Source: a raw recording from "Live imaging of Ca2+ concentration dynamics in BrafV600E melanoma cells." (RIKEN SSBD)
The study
The authors ask what triggers Ca2+ transients in mouse tumour cells, used as a proxy for prostaglandin E2 secretion. The collection includes intravital movies of parental and modified tumours at different ages, wide-field movies of cultured cells given agonists, and whole-mouse bioluminescence.

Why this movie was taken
It is one recording of the Ptgs2-knockout (no COX-2) condition, which can be set beside parental tumours. A subcutaneous BrafV600E melanoma in a skin flap of an anaesthetised mouse was imaged by two-photon microscopy (930 nm), on day 4 after implantation (inferred from the folder name). No stimulus or drug is recorded. Green: GCaMP6s in the tumour cells, brighter when cytosolic Ca2+ rises; steady brightness can also reflect expression level or autofluorescence. Blue: second-harmonic signal, mainly collagen. Channel identities are inferred. Single panel, single optical plane, 0.828 µm per pixel (field about 424 µm); 31 frames, one every 60 s, 0 to 1803 s. Events shorter than a minute can be missed or appear in one frame only. Light smoothing, fixed contrast, no correction for tissue motion or focus drift.

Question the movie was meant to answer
Do tumour cells lacking COX-2 show changes in Ca2+ signal over 30 min without a recorded stimulus and, if so, in which cells and how often?

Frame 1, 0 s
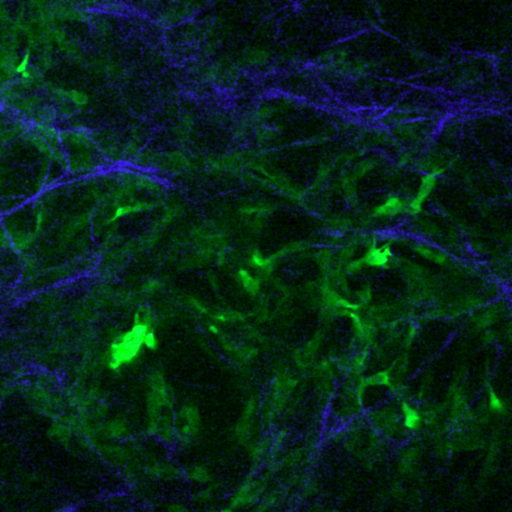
These are BrafV600E melanoma cells four days after implantation under mouse skin, still settling into the host's collagen, which gives the second-harmonic signal. In many cell types, a rise in cytosolic Ca2+, released from the ER or entering from outside, brings cytosolic phospholipase A2 to internal membranes, where it frees arachidonic acid. COX-2 then starts that lipid's conversion to prostaglandin E2, which can signal back through receptors on tumour and immune cells. These cells lack COX-2, so they should make little PGE2 of their own, though host cells may still supply some. The movie therefore asks whether Ca2+ transients persist when the enzyme downstream of Ca2+ is gone, which bears on whether the tumour's own PGE2 feeds back on them.

At the start, most tumour cells give only dim GCaMP6s signal, consistent with low resting Ca2+. They are elongated or branched and lie among collagen bundles that curve around dark spaces, possibly vessels, fat or unlabelled host cells. A scattered minority is brighter, including one intense, compact cluster and several spindle-shaped cells with thin processes. One frame cannot separate raised Ca2+ from high sensor expression, dying cells with lasting Ca2+ overload, or autofluorescent host cells; brightness that rises and falls would point to Ca2+ signalling.

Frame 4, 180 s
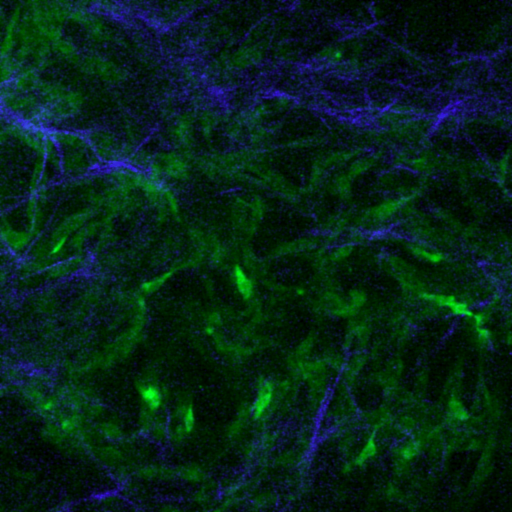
Individual COX-2-deficient tumour cells are raising and clearing cytosolic Ca2+ within minutes, mostly out of step with one another. The intense cluster has lost its bright signal by 60 s, leaving only a dim band of cells, and most other bright cells also fade. Different cells then light up for a frame or so: a spindle cell at 60 s, a triangular cell with a long process at 120 s and a branched cell at 180 s. Three cells around the dark space, dim until 120 s, brighten together at 180 s. They lie about 40-90 µm apart, so a shared signal such as ATP is possible but chance is too.

This turnover makes lasting Ca2+ overload or fixed sensor expression unlikely for most bright cells, though one compact central cell stays bright throughout. Release from the ER, then pumping by SERCA and PMCA, would probably suit this pace. The collagen and cells slide together by about 5 µm, so focus drift may explain some changes, but less easily cells that brighten in place. Tumour COX-2 is evidently not required for such transients; host PGE2 could still contribute.

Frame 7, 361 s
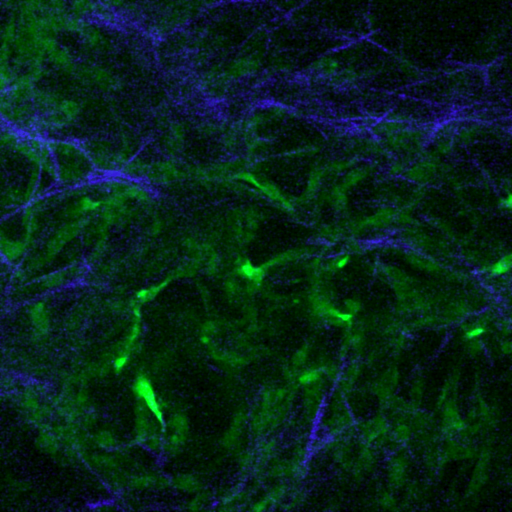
Ca2+ transients continue in the COX-2-deficient tumour, and several cells that fired earlier now fire again. The clearest is a touching pair of elongated cells beside the collagen: bright at 0 s and dim at 180 s, they flare together at 240 s, process included, and are mostly dim again in place by 300 s. A tapered cell near the tissue edge, bright at 0 and 60 s, also returns at 240 s, and a central cell with a long process, bright at 0 s, returns at 361 s. Return after 4-6 min would fit cells under steady stimulation that fire again once their IP3 receptors and ER stores recover, though this is a guess. The pair's coincidence suggests a shared trigger, perhaps ATP or gap-junctional IP3, but sampling is too slow to show which fired first.

Cells along the rim of the lower dark space fade by 240 s, then brighten at 300 s and more widely at 361 s. A spindle cell there becomes intense beside the broader body that was bright at 180 s, and is probably its neighbour. The compact central cell, the earlier exception, has dimmed by 240 s, which weakens lasting overload.

Tissue and collagen have slid together by about 11 µm, so repeats are recognised by a cell's place among its neighbours.

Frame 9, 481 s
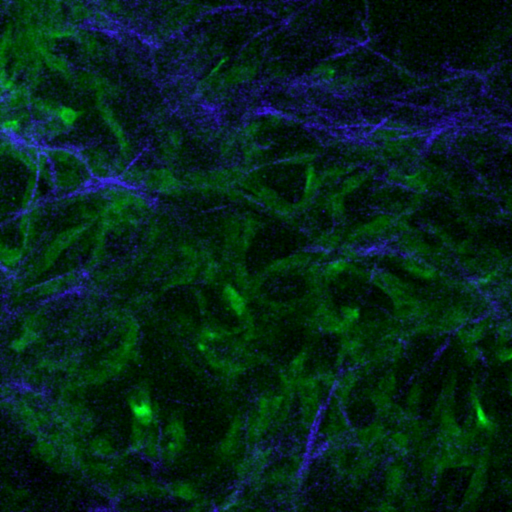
The COX-2-deficient cells keep making brief, local Ca2+ transients, many of them repeats, with fewer intense ones at 481 s. The triangular cell that fired at 120 s fires again at 421 s, five minutes later, together with its long, winding process and the branched body at the process's far end. That body had its peak a minute after the triangular cell the first time, so these are probably two cells that may be coupled, rather than one extended cell. Both fade by 481 s, when the tapered cell about 30 µm away is bright. It also fired at 0-60 and 240 s, so its own timing explains this as well as a relayed signal does.

The chain along the dark-space rim and the central cell with a long process, both bright at 361 s, dim within a minute, and their faint bodies remain, as Ca2+ clearance predicts. The compact central cell, dim at 361 s, is intense again at 421 s and still partly raised at 481 s, so some responses last longer. The rim spindle fades before the broader body beside it, bright at 180 s, fires again. A rounded cell near the upper collagen, bright at 60 s, brightens over 421-481 s, suggesting slower Ca2+ entry or drift into focus.

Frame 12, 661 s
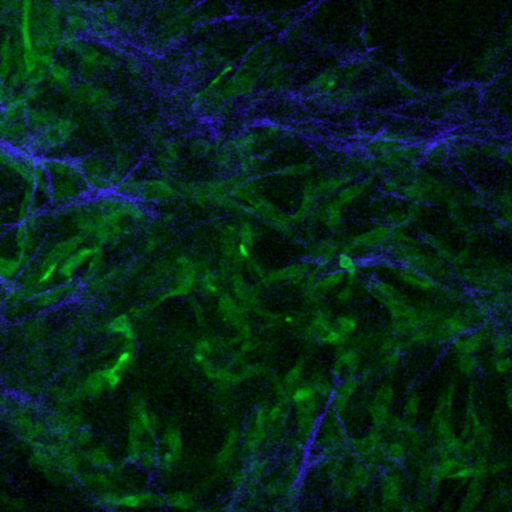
The COX-2-deficient cells are still firing Ca2+ transients, and the strongest flares are again cells that have fired before. At 541 s the spindle cell above the collagen band fills with GCaMP6s signal out to its forked process, as it did at 0 and 240 s, and so does a long-tailed cell below the band that fired at 180 s. Both are dark by 601 s. Their return with the same shape, at the same place among the same neighbours and after 5-6 min, fits repeated Ca2+ release in resident cells better than focus drift.

Each flare is followed at 601 s by a bright body 25-35 µm away. These are resident neighbours too: one fired with the spindle cell at 0 and 240 s, the other at 300-361 s. ATP or coupling could link each pair, but cells with similar firing intervals would also fall close together by chance.

At 661 s the crescent of cells along the left rim of the dark space, which was active at 300-361 s, lights up in place. The rounded cell near the upper collagen has faded by 541 s, so its slow rise ended quickly. A compact cell at the collagen returns where it was bright at 421 s. It shows weakly in the second-harmonic channel, but so do other strongly firing cells, so this does not mark it as a host cell.

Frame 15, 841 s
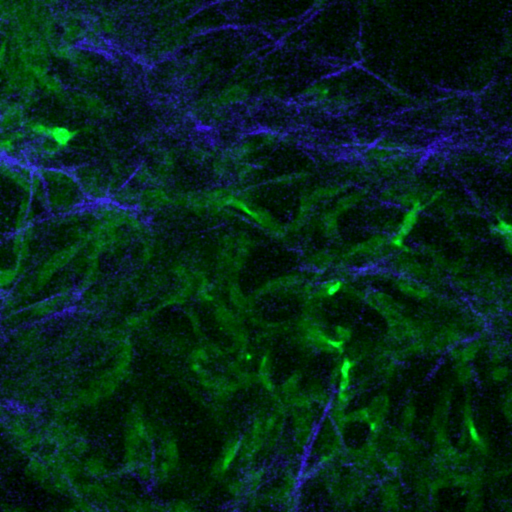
The COX-2-deficient tumour cells now fire in local groups, then more widely, and most of the strong responders are repeats. The rim crescent has cleared by 721 s, when several central cells flare together, including the cell with a long process that fired at 0 and 361 s. Its process stays faintly in place before and after, as expected for Ca2+ filling and leaving a resident cell. A small bright profile about 32 µm away was already lit at 661 s, so ATP may have spread from it, but this is not shown. By 781 s this group has mostly dimmed and the triangular and branched cells, well over 100 µm away, flare together as they did at 421 s, six minutes earlier. Most cells between stay dim, which favours separate timing over one continuous wave.

At 841 s that second group is dark and bright cells are scattered across the tissue. They include the spindle cell for the fourth time, at intervals of 4-5 min, and the tapered cell. A cup-shaped cell, which also fired at 361 s, and an elongated one beside a collagen fibre brighten together, perhaps through coupling or by chance.

The compact cell at the collagen dims to a faint ring in the same place at 721 s, which fits Ca2+ clearance at least as well as a host cell leaving the plane.

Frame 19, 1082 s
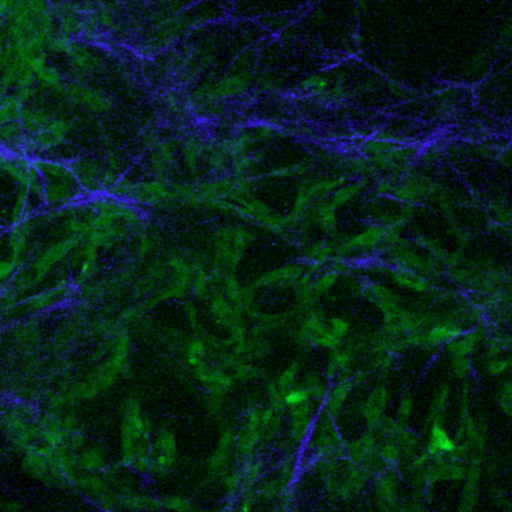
The COX-2-deficient tumour passes from widespread firing into a silent minute, then starts again with cells that have fired before. Most cells bright at 841 s have cleared their Ca2+ by 902 s, including the cup-shaped and elongated cells, whose dim bodies remain. Activity moves to the compact central cell, thin processes above it, and the long-tailed cell near the collagen, which fires with the neighbour that followed it by a minute at 601 s. At 962 s the central cell is still raised and a neighbour about 25 µm away has joined it. That neighbour also fired at 781 s, so recruitment is possible but not needed.

By 1022 s no cell is intense, yet the resting outlines and collagen persist, so low Ca2+ explains the lull better than lost focus. At 1082 s a compact cell beside a collagen fibre and the triangular cell flare. The triangular cell has now fired at 120, 421, 781 and 1082 s, every 5-6 min, which is more regular than random firing would usually give. In cultured HEK cells, such intervals combine a refractory period with a chance delay while the cell recovers from feedback [PMC12373179]; the same could set the pace here.

The tissue jumps back by about 13 µm between 1022 and 1082 s, but the same cells stay in view, so this shift did not produce the change.

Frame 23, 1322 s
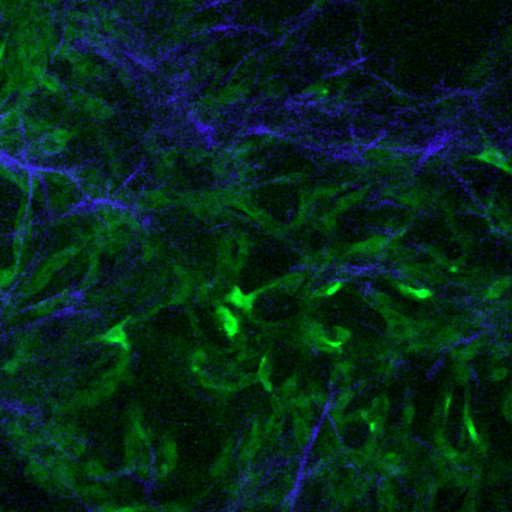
The COX-2-deficient tumour passes through another lull, then fires in many cells at once, so the quiet at 1022 s was not a lasting shutdown. At 1142 s the long-tailed cell, already slightly raised, becomes intense along its process for at least the fourth time, four minutes after its last firing. The branched cell, last bright at 781 s, flares far below it. Both clear by 1202 s, when the spindle cell and others respond. By 1262 s nearly all are dim although resting cells and collagen persist; one cell at the lower dark space is bright.

At 1322 s about ten cells are bright, most of them repeats. Two beneath the collagen arch flare in place: one was rising slightly at 1262 s, the other was only dim, suggesting different onset times. The first also fired with the cup-shaped cell at 361 and 841 s and does so again. With this many active cells some matches are expected by chance. The compact central cell fires at 1202 s, is dim at 1262 s and fires again at 1322 s with its neighbour, so it can recover within two minutes.

Dim cells between the scattered responders argue against one continuous wave. A weak shared cue or coinciding individual rhythms could explain the burst. The triangular cell near the upper collagen was also visible at 421 s, so it is probably a resident cell.

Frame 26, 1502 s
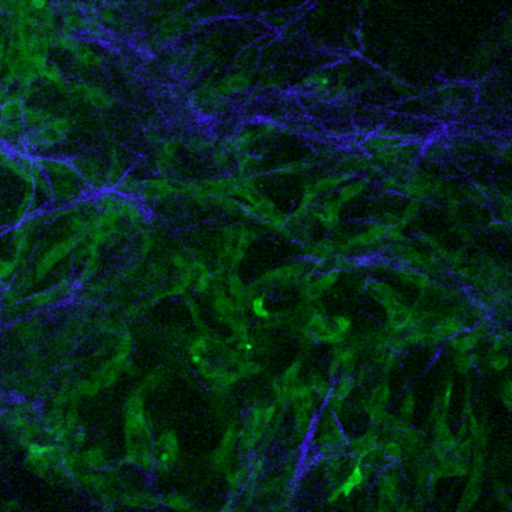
The COX-2-deficient cells quickly end their burst and return to sparse, local Ca2+ transients in cells with their own firing history. By 1382 s the central pair and most other responders are dim. The two cells beneath the collagen arch recover at different rates: one clears within a minute, while the other is still partly raised at 1382 s and dims by 1442 s. Their faint bodies remain in place, favouring cell-by-cell differences in Ca2+ release or pumping over focus drift.

The triangular cell fires at 1382 s, again five minutes after its last flare at 1082 s. The long-tailed cell and its neighbour fire end to end at 1442 s, five minutes after the long-tailed cell's previous firing. At 1502 s a crescent-shaped cell beside a central dark space, seen at 781 and 962 s, and the branched cell, last bright at 1142 s, fire again. The branched cell trails the triangular one by two minutes this time, having fired with it at 421 and 781 s, so any coupling between them is loose. Continued firing argues against a tissue-wide refractory period; recovery seems to run separately in each cell.

Small round spots that stay bright are probably debris or autofluorescence rather than transients.

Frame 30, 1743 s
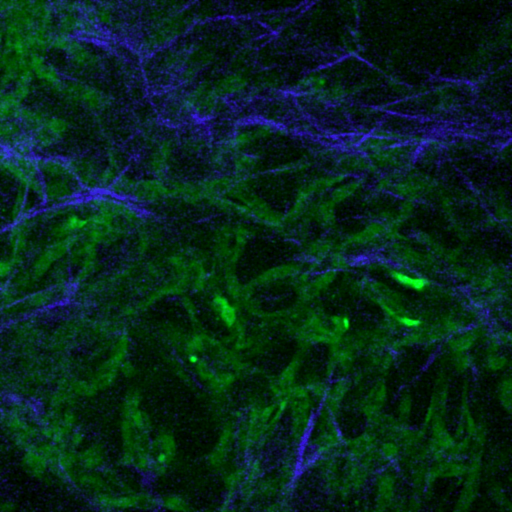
The COX-2-deficient tumour again goes from near silence to scattered firing, as a recurring set of cells takes turns. The crescent-shaped and branched cells clear by 1563 s, when a cell at the edge of the dark space becomes intense, as it did at 120 and 1202 s. At 1623 s only a slender cell at the far left collagen stands out, one that has fired about every four minutes since 1202 s. At 1683 s the spindle cell fills out along its process, the compact cell at the collagen band flares and so does the triangular cell, five minutes after its last flare. All three fade by 1743 s. The spindle cell had been dim for eight minutes, so it may have skipped a turn or fired between frames. The collagen-band cell has the place and shape it had at 421 and 661 s, which favours a resident cell with Ca2+ transients over a passing host cell.

At 1743 s the compact central cell brightens in place, as do two elongated neighbours about 30 µm apart, perhaps sharing ATP. The dark-space-edge cell shows a narrow bright strip for two frames, probably local Ca2+ release or an overlapping neighbour.

The lulls at 1022, 1262 and 1623 s are unevenly spaced. Individual cells repeat at intervals near five minutes, but the tissue has no common beat; a lull can arise when their turns happen not to overlap.

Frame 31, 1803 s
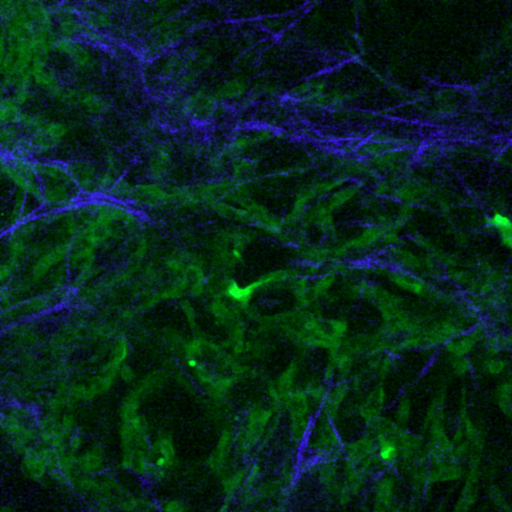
The COX-2-deficient cells are still firing Ca2+ transients in the last minute, and the strongest are again earlier responders. The central cell between two dark spaces fills with Ca2+ along its process, as it did at 0, 361, 721 and 1322 s. Its process was already faintly visible in place, so a Ca2+ rise is likelier than drift. The compact central cell about 20 µm away, which fired at 1743 s, has dimmed. The two have fired together at 721 and 1322 s and a minute apart at 361-421 s, so local recruitment by ATP or coupling is possible, though chance is not excluded. A compact cell far below brightens in place, as at 0-60, 781 and 1202 s, and a cell at the tissue edge returns where it was bright at 361 and 841 s.

The elongated pair clears unevenly: one remains slightly raised in place, the other is lost in the dim background, so a shared onset need not mean equal Ca2+ clearance.

Over 30 min, then, tumour COX-2 is not required for brief, mostly asynchronous transients, nor for individual cells to repeat them every few minutes. Whether its loss changes their frequency needs counts against parental tumours of the same age; host PGE2 remains possible.

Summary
In BrafV600E melanoma cells, a Ca2+ rise can activate phospholipase A2, whose arachidonic acid COX-2 turns toward PGE2. In MDCK cells, knocking out COX-2 or this phospholipase, but not COX-1, nearly abolished the PGE2 signal that follows evoked Ca2+ rises [PMC10945702]. Here the tumour cells lack COX-2, yet brief Ca2+ transients continue throughout, as reported by GCaMP6s. Most cells rest dim while a minority fills with Ca2+, often out along a process, and usually clears it before the next frame. ER release followed by SERCA and PMCA pumping would fit this pace.

The active minority largely repeats. Tissue and collagen slide together by up to about 40 µm by 1022 s and jump back by 13 µm at 1082 s; allowing for this, about 80% of transients come from places that fire more than once. The triangular cell fires at 120, 421, 781, 1082, 1382 and 1683 s, and other frequent responders repeat at a median interval of about 5 min.

Cells fire out of step, so the tissue has no common beat. Busy minutes (0, 361, 841 and 1322 s) and lulls (1022, 1262 and 1623 s) are unevenly spaced. Counts vary somewhat more than independent cells would give, so a weak shared influence is possible.

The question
Yes: cells lacking COX-2 show Ca2+ changes over 30 min without a recorded stimulus. The movie answers this part clearly. The best evidence is cells that brighten and dim while their faint bodies stay put, then do so again in the same place and shape: the spindle cell beside the collagen at 0, 240, 541, 841, 1202 and 1683 s, and the triangular cell above.

"Which cells": a scattered set of spindle, branched, triangular and compact cells, with about 37 of some 60 active places firing at least twice. "How often": the most active cells fire about once every 4-6 min, and the field holds none to about twelve clearly bright cells per frame. Activity falls from about seven bright cells per frame in the first ten minutes to about four in the last ten; tissue movement may contribute. These counts depend on the brightness threshold, and one-minute sampling can miss transients.

Untreated parental cells also repeat. One on day 14 fired six times at 4-6 min intervals, and several in 15-min recordings repeated near 5 min, with flares mostly about 35-60 s wide at half height. The repeating pattern is therefore not peculiar to COX-2 loss. A difference in frequency cannot be judged, because no parental movie examined was known to match in age and contrast is set separately for each movie. Host PGE2 is not excluded.

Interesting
1. Individual cells behave like slow oscillators. The nine most active places have much more even intervals than random firing would give. Steady Gq-coupled input with recovery of IP3 receptors and ER stores could set the pace: uveal melanoma cells with constantly active Gq oscillate at about 0.2 per minute and need Ca2+ entry [PMC12450637], though that mutation is not known in these cells. Confident of the repeats, fairly sure of the rhythm, unsure of its cause. Image every few seconds for an hour, with a Gq or Orai inhibitor.

2. Neighbours sometimes fire together or a minute apart. The long-tailed cell and its neighbour 26 µm away do so repeatedly, perhaps through ATP or gap junctions. Across the repeating cells, however, near neighbours do not coincide or follow one another more than chance predicts. Low confidence in a relay. Image every second, then use apyrase, P2Y blockers or gap-junction blockers.

3. Cells firing together can recover differently: beneath the arch, one clears by 1382 s while the other is still raised. Ca2+ release, store-operated entry or pumping may vary between cells. Moderately sure of the difference, unsure of its cause; use faster volumetric, ratiometric imaging with SERCA or Orai inhibitors.

